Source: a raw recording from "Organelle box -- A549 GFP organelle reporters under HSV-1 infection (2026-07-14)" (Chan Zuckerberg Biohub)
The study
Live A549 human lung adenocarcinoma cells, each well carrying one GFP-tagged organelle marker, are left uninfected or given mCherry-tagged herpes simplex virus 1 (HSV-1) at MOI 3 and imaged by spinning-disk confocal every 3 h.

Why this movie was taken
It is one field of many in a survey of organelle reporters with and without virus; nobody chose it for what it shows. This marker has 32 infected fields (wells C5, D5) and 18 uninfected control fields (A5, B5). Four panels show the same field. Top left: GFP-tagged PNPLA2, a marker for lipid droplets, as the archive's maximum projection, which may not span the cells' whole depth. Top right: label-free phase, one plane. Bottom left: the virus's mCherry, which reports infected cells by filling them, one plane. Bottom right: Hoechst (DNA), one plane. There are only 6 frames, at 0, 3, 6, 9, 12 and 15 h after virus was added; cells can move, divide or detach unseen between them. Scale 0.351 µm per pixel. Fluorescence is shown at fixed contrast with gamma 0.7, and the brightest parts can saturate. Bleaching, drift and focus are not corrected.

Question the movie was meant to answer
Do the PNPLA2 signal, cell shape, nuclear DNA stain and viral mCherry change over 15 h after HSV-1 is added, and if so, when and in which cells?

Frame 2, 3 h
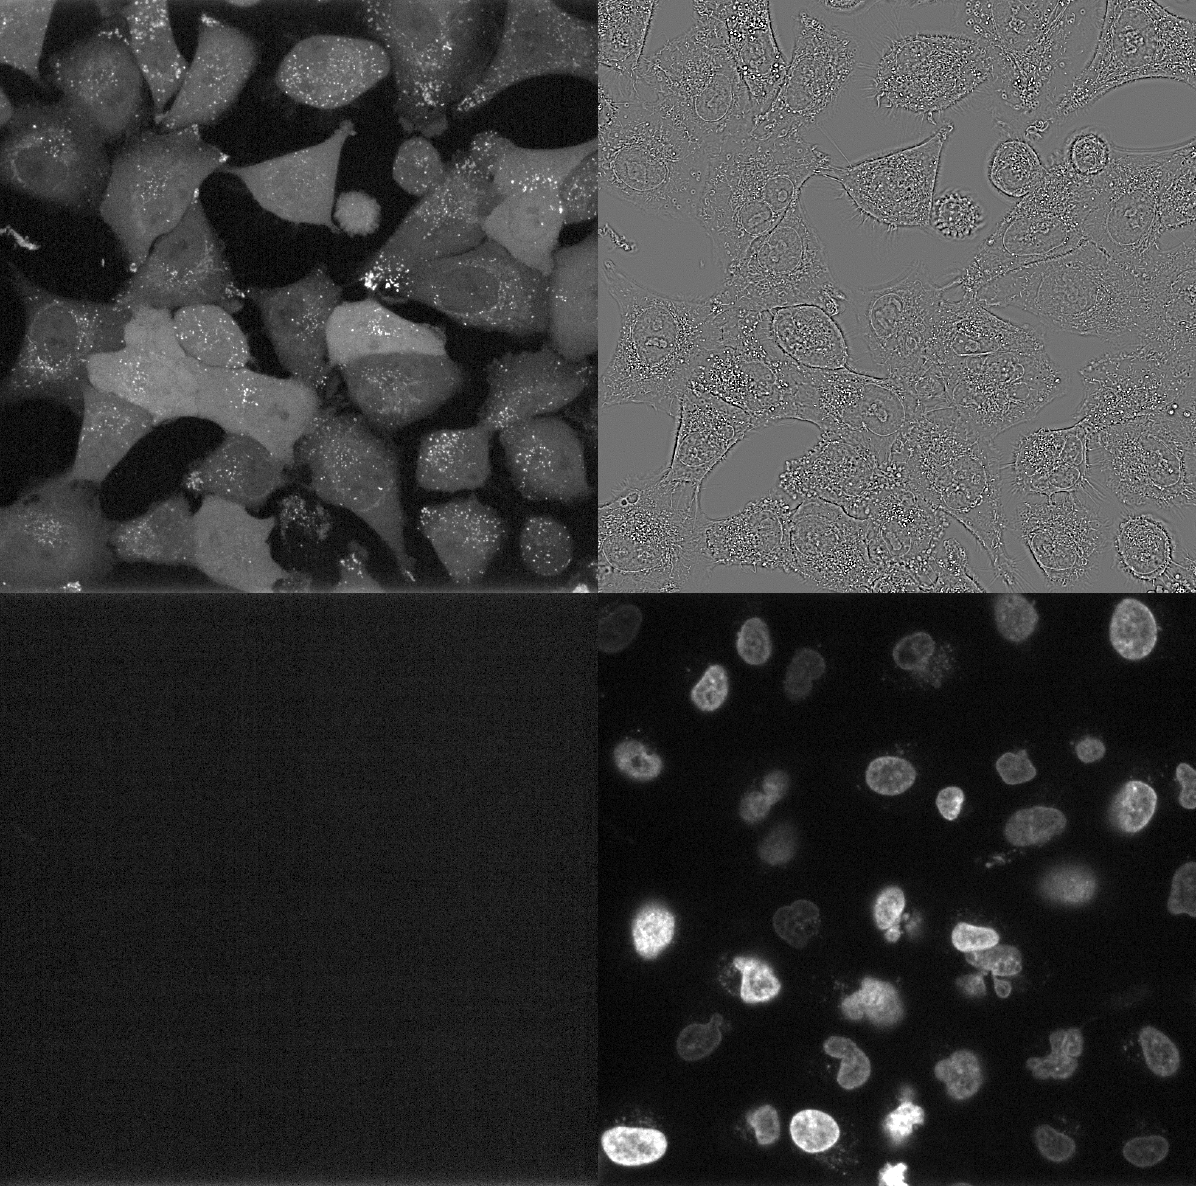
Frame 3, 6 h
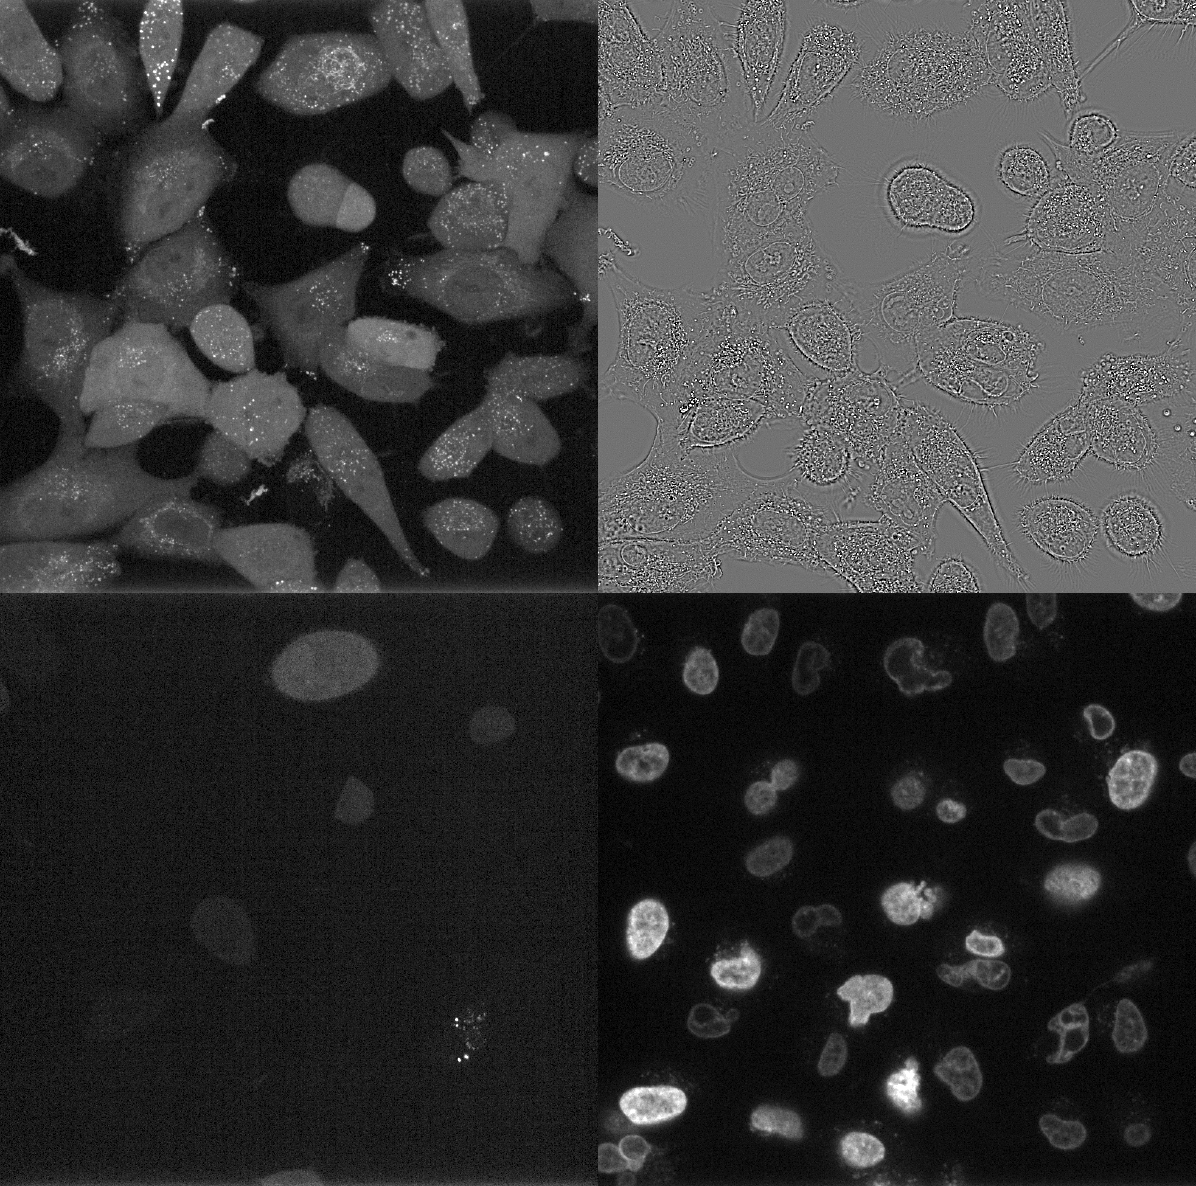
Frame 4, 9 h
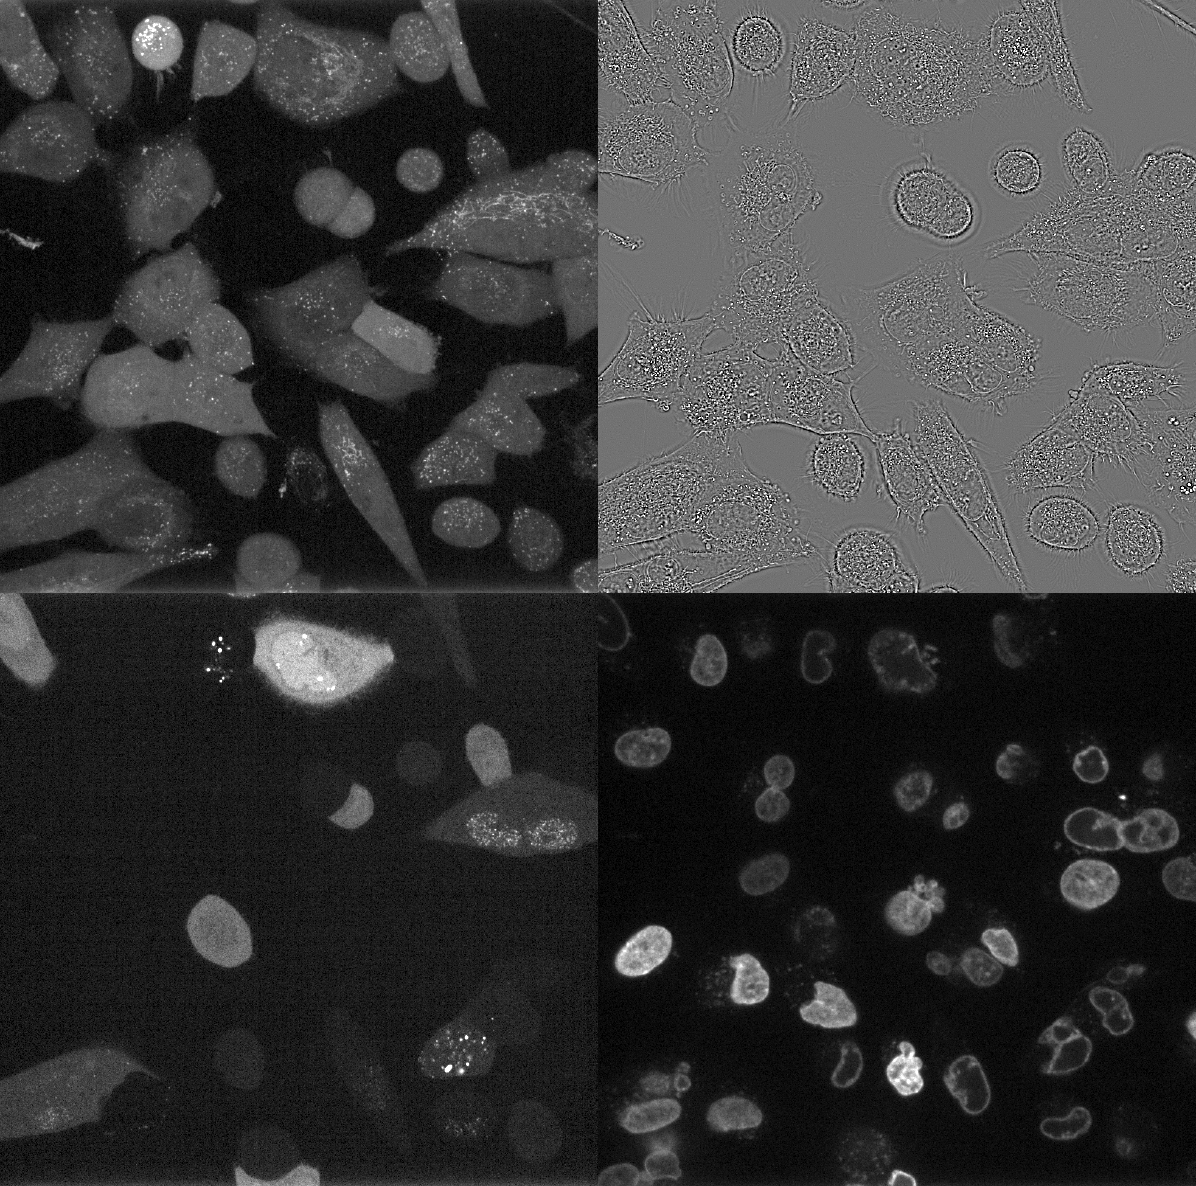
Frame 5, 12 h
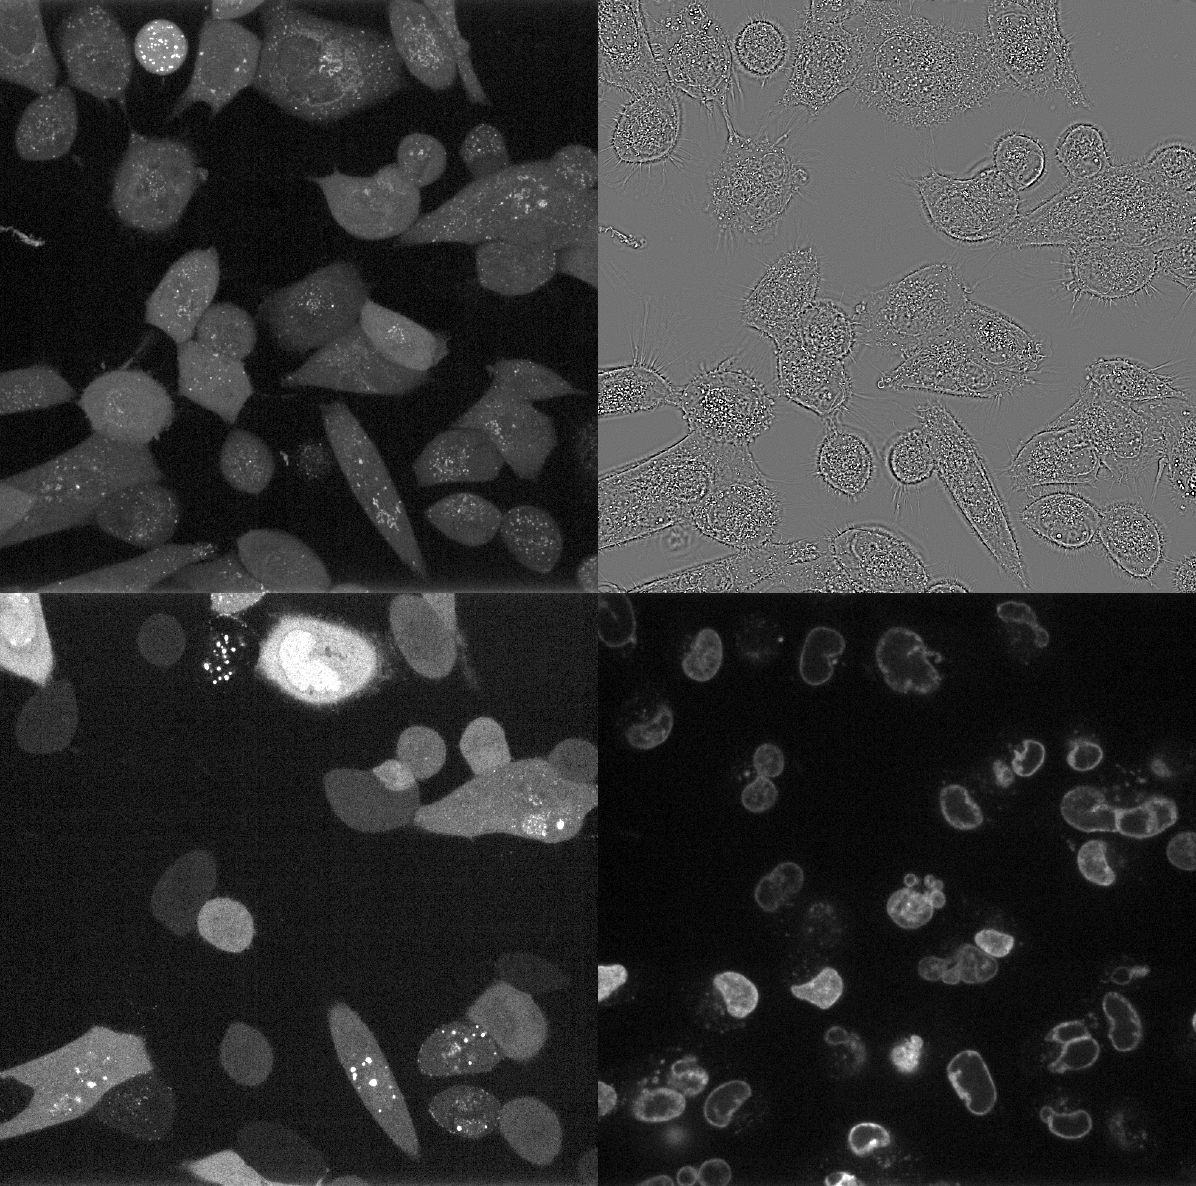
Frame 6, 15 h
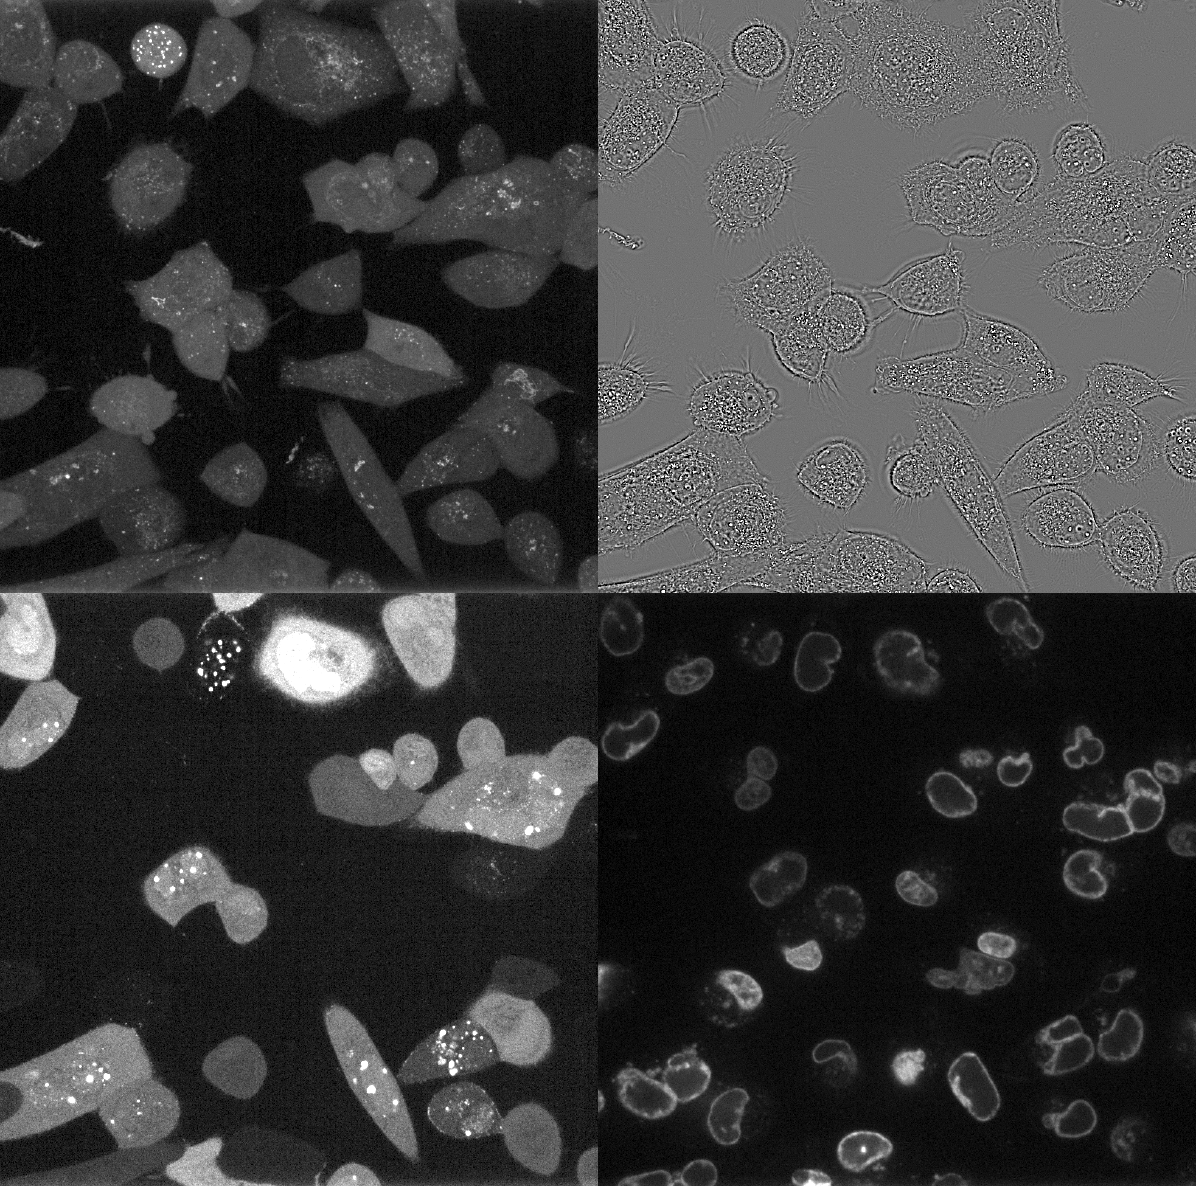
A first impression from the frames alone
MCherry stays in dots over the nucleus for at least 6 h with almost no cytoplasmic filling. Frames: a few dots at 9 h become many bright, rounded dots at 12 and 15 h, while the cell body stays close to background. The background describes the reporter as filling infected cells, and nearly every other positive cell does fill. Knowledge: dots would fit a fused capsid or nuclear viral protein, and such fusions can aggregate. Inference: the stock may contain a reporter variant, this cell may be blocked between nuclear accumulation and cytoplasmic spread, or the reporter may be sequestered as it is made.

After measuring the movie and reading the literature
A few infected cells show viral dots, not filling
In 2 of 88 red-positive, herpes-infected cells (5 of 88 if faint ones are included) the viral red label forms dots in and around the nucleus while the rest of the cell stays almost dark, a pattern that resembles a known virus-shell label, although what the label is attached to was not tested.

What cannot be settled comes first. No paper or construct comes with these data, so what the dots are made of was not tested, and the only co-occurrence test of a two-virus mixture came out against it, weakly and with a biased denominator (5 seen, 9.6 expected, p = 0.04).

What is seen is firm. In the named cell, mCherry is absent to 6 h, then forms 11 dots, all inside the Hoechst outline, at 9 h and 25 and 33 peaks later, 18 and 21 of them inside. The cytoplasm gains about 15 units on a 1000-unit scale, against about 860 next door. So filling is very low rather than absent, and late signal is not wholly nuclear. Across four infected movies, 5 of 88 mCherry-positive nuclei have dots with little fill, only 2 of them bright; the number depends on the fill cut-off. The second bright cell is in the other infected well. Two uninfected wells lack dots.

Could imaging produce it? mCherry is one unaveraged plane, so fluorescence elsewhere in depth is unseen, and 3 h gaps hide movement. But the same plane shows neighbours filled, and the reported dots exceed control noise about twentyfold. Reduction and gamma cannot make dots in infected wells only. Saturation hides true dot size and masks dots in very bright cells. GFP is not raised at the dots, although GFP is a projection.

Biologically, the target's nucleus grows and its chromatin moves to the rim (Hoechst ratio 0.86 to 2.38), so nuclear infection advances; egress was not tested. Late dots in such a nucleus, and one cell passing from nuclear grain to coarse dots, resemble the published course of tagged VP26. I infer a capsid-type label, unproved.

Dots and filling seem controlled separately: no correlation across 38 dotted cells (rho -0.14, p = 0.41), and of 22 trackable ones 8 showed dots first, 4 fill first and 10 both together. That fits a mixed or rearranged stock (about 40%) or one fusion partitioning differently between cells (about 35%); the data do not separate them. The edge ring in the D5_15 cell is strong at 9 h but by 15 h not distinct by the ratio used, so I do not count it as proof of egress.

Capsid-label dots are known, and pseudorabies work paired a nuclear VP26-mRFP with a filling red reporter on purpose. What is left is a caution for this archive: scoring infection by mean red filling could miss a few infected cells, and the stock deserves sequencing and plaque checks.

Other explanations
1) One fusion construct whose product is particle-bound in some cells and soluble in others. About 35%. For: no second virus needed; 33 of 38 dotted cells also fill (>60); both bright dots-only cells gain slight fill; the co-occurrence test leans this way. Against: fill ranges from 36 to about 900 with dots bright at the low end and weak in the brightest cell; order varies.
2) Dots on another viral nuclear protein or nuclear condensate, not capsid. About 12%. Late, replication-compartment-like position does not separate these.
3) Block between nuclear accumulation and cytoplasmic spread in the target. About 8%. Against: nucleus grows and chromatin marginates. These show nuclear progression only; they do not test egress, so reduced egress is open.
4) Concentration-driven aggregation of a filling mCherry. About 3%. Against: no positive dot-fill relation and bright dots at fill about 36.
5) Single-plane sampling, bleed-through, debris or display. About 2%. Controls and the GFP test argue against; signal above or below the plane cannot be measured.

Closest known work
Nearest opened: PMC3432071, HSV-1 with GFP- or mRFP-tagged VP26; nuclei go single, grainy, aggregate; aggregates hold capsid proteins; mRFP tags aggregate least and late. Same: dot form, timing, grainy stage. Differs: defined construct, Vero cells, fixed; the passages read report no dots-only versus filled split.
PMC3116869 (opened in part): pseudorabies VP26-mRFP labels nuclei with cytoplasmic puncta, while a second virus's dTomato fills cells. Same: one red pattern per virus, nuclear/punctate or filling. Differs: deliberate, neurons, PRV, and Cre removes dTomato in dual-infected cells.
PMC4664988 (opened in part): VP26 fusions including mCherry give nuclear capsids and aggregates. Same kind of dots; no mixed filling reporter in the passages read.
PMC5977239 (opened in part): HSV-2 VP26-mNeonGreen has nuclear, cytoplasmic and membrane signal; some earlier constructs reverted to non-fluorescent virus. Differs in species and colour.
PMC5138200 (opened in part): mixed single-colour HSV-1 gives cells of varying hue. Differs: nuclear-tagged reporters, MOI 10-100.
Left as new: only that dots-only, filled-only and mixed patterns coexist in this archive's stock, whose record describes filling alone.

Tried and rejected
First dot counter scored edges and texture of filled cells and gave 0 dots-only cells because residual fill passed a threshold of 25; discarded. At the refined count, the dots-only number depends on threshold: fill cut 25 gives 0-1, 40 gives 4-5, 60 gives 4-5 (dots >=2: 1, 5, 5). PNPLA2-GFP at the red dots, suspected by eye: not supported. 'Dots brightest where fill is lowest' as a general rule: withdrawn (rho -0.14, p = 0.41). Edge ring as proof of egress: withdrawn. D5_15 profile at 6 h invalid because masks merged. 16 of 38 dotted cells could not be tracked for order.

